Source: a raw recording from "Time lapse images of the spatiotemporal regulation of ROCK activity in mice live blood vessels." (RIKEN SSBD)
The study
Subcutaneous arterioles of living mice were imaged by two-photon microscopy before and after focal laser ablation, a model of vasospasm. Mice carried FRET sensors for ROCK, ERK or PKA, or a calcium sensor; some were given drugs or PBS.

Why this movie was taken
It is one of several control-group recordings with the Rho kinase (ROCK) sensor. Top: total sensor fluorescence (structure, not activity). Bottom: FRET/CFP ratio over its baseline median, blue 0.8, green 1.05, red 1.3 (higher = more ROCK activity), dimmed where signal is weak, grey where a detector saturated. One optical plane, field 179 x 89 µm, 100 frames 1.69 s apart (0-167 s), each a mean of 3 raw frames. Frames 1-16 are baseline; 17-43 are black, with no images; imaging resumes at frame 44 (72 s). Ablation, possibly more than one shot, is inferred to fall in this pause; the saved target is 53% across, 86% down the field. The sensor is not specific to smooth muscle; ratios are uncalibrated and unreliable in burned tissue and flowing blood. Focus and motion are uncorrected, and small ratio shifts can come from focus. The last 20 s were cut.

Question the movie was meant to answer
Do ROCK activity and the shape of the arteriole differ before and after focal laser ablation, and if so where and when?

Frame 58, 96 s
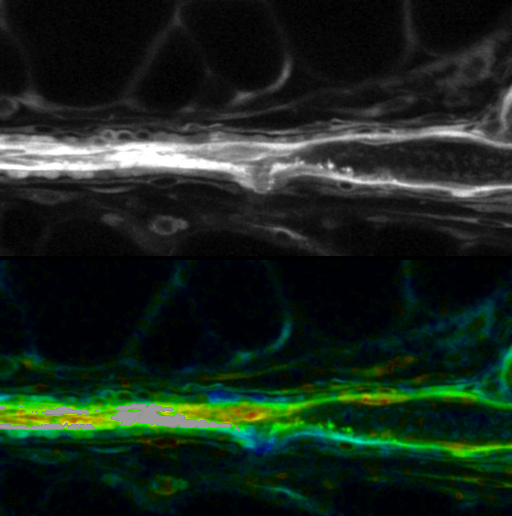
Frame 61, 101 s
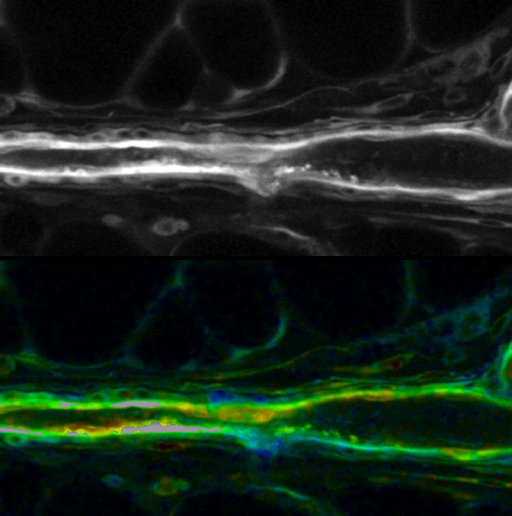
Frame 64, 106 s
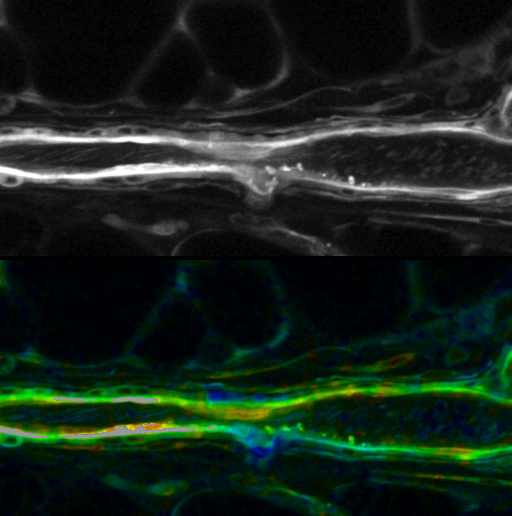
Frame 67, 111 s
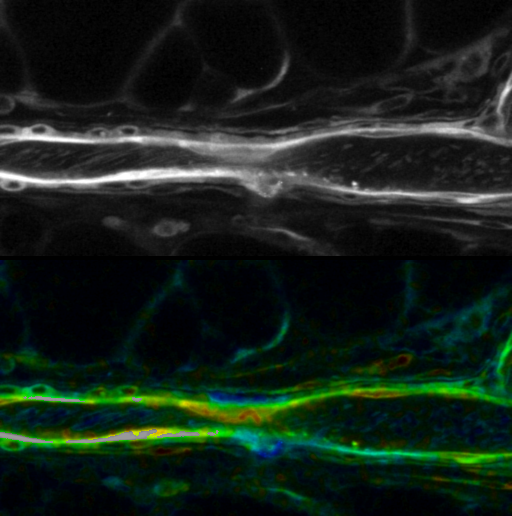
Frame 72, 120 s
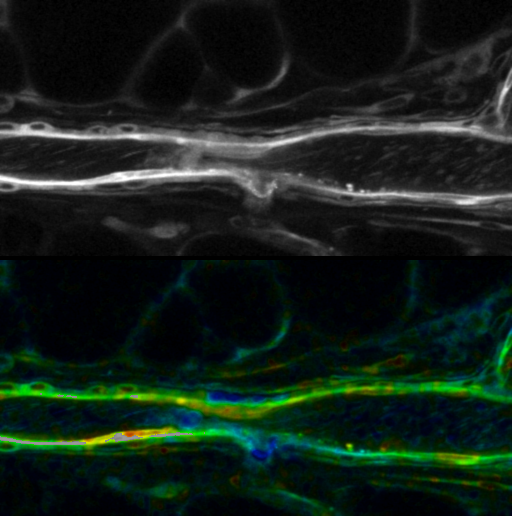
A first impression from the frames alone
The two hottest ROCK patches lie at the two places slowest to reopen. Frames: ROCK ratio does not track dilation over the whole wall, but in space the highest persistent ratios are in the inward-bowed near lower wall and in the pad at the throat. These are also where calibre lags. The lower patch is strongest about 105-133 s and looks weaker by 147-167 s as that stretch widens. Inference: ROCK may not start the spasm but may hold local residual tone. The patch borders saturated pixels, and averaging three raw frames could hide partial clipping that biases the ratio.

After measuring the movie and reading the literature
Warm Rho-kinase patches do not predict slower reopening
After a laser wound makes a mouse arteriole clamp shut, the two strongest patches of Rho-kinase sensor signal lie in wall that reopens late, but in this one vessel stronger signal did not predict slower widening afterwards, and only one of four other measurable vessels showed a clear match between signal and narrowness.

The decisive measurement went against the idea, so it comes first. If Rho-kinase activity holds the wall shut, wall with a higher sensor ratio should widen more slowly afterwards than equally narrow wall with a lower ratio. In this vessel it did not: the partial correlation for mean wall ratio was zero or positive in 9 of 9 window and region combinations, and 8 of 9 were positive when distance to the wound was also held constant. Cause itself cannot be tested here; that needs an inhibitor given after constriction.

What is seen is real. When the laser wounds the arteriole it clamps shut, then reopens first on the right (half width at 93-105 s), then far left (112-115 s), and last or never at the wound. Two patches are warmest. The lower wall about 32-57 um from the left edge reads 1.13-1.20 against a 1.02 baseline; the pad facing the wound reads 1.09-1.16 on its lumen side and 0.85-0.95 on its outer side over the central part. Wall of equal brightness elsewhere reads about 0.09 lower than the lower patch, so saturation is an unlikely cause. Averaging three raw frames could still hide some clipping, since raw frames are not available.

The match to slow reopening is partial. The pad lies at the slowest place, where a thrombus also disturbs the width measurement. The lower patch is only 5-10 s behind the cool wall to its left, and its stretch widened from about 35% to 68% of baseline while hot. With the wound region excluded, mean ratio and time to reopen correlate (rho 0.71-0.82, shift-test p 0.04), but not with it included, and the link shrinks on the left once distance is controlled. A warm stretch of upper wall on the right reopened early.

Of four other measurable vessels, one repeats the pattern: in 200115_4b the still-narrow side climbs from 1.04 to 1.24, though it was already warmest before ablation, and its change from baseline relates to width only at p 0.07-0.09. Three do not, 200617 with the opposite sign; a fifth is saturated.

My reading, an inference, is that surviving wall near a wound keeps a raised ratio and relaxation also arrives there late, without one shown to cause the other. The nearest opened paper shows ROCK maintaining constriction in isolated arteries; only the fine spatial placing would be new. The source paper was not found.

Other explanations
1. ROCK locally holds residual tone (first reader), about 12%. For: in 200115_4b the segment at 105-125 um stays 1-3 um wide while median ratio climbs from 1.04 to 1.24 and saturation falls to 0; the left, wider side stays about 1.08. Change from baseline versus width there: rho -0.53 to -0.61, shift p 0.07-0.09; partial on baseline -0.58 to -0.68. ROCK-maintained constriction is established in isolated arteries. Against: that segment was already warmest at baseline (p90 1.17); 3 of 4 measurable movies lack the relation; the forward test in the main movie came out against it.
2. Optical or cell-identity effect, about 18%. For: sensor is in many cells; the view shifts by about 3-10 um between baseline and later frames; late flicker; cell-shaped warm profiles at baseline in other movies. Against: intensity-matched excess of about 0.09; main-movie baseline-late map rho 0.12.
3. Detector clipping, under 5%. Averaging three raw frames could hide partial clipping and raw frames are not available, so not fully excluded. Against: equally bright wall elsewhere is not warm; the excess persists when saturation is low; 200115_4b, not described as averaged, has its hot segment at saturation 0.
4. Passive tethering of the throat by burned wall or thrombus, ROCK incidental: not excluded and compatible with the best explanation.

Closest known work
NEAREST OPENED: PMC1315339 (passages): endothelin constriction of isolated gerbil artery outlasts the calcium rise and is maintained by Rho-kinase calcium sensitisation, reversed by Y-27632 and fasudil. Same: ROCK as keeper of prolonged constriction. Differs: isolated vessel, no ROCK imaging, no wound, no spatial map. What is left as new is only the micrometre-scale placing of warm patches beside and opposite a wound in a living vessel; a role in holding tone is not shown. PMC11548655 (passages): ROCK FRET sensor in fibroblasts, calcium activates ROCK; no vessel. Listing only: PMC4188025 (FRET calcium in mouse ear arterioles), PMC4196583 and PMC13616743 (FRET cGMP and dilation in living vessels), PMC12650322 (review of ROCK in sustained tone).

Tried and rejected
Clipping as main cause (intensity matching, rim removal). A whole-vessel ratio-width rule (a check first pass, which stopped on an array-size error after rho 0.15-0.31). Ratio as predictor of slower later widening (a check was a failed run). Late ratio against width in 191128_1a: rho 0.25 all bins, -0.21 excluding wound; an earlier mid-movie window gave -0.60, p 0.10. 200616_05: change versus width 0.48 and 0.05; 200617: 0.38 and 0.54, opposite in sign to the claim. Width tracing in other movies is rough, with invalid baselines in saturated 191212_4a and parts of both PBS movies. Per-position baseline subtraction was dropped because the field shifts between baseline and later frames. Hexamethonium movies were not opened (openings spent on controls); no fasudil movie was listed.

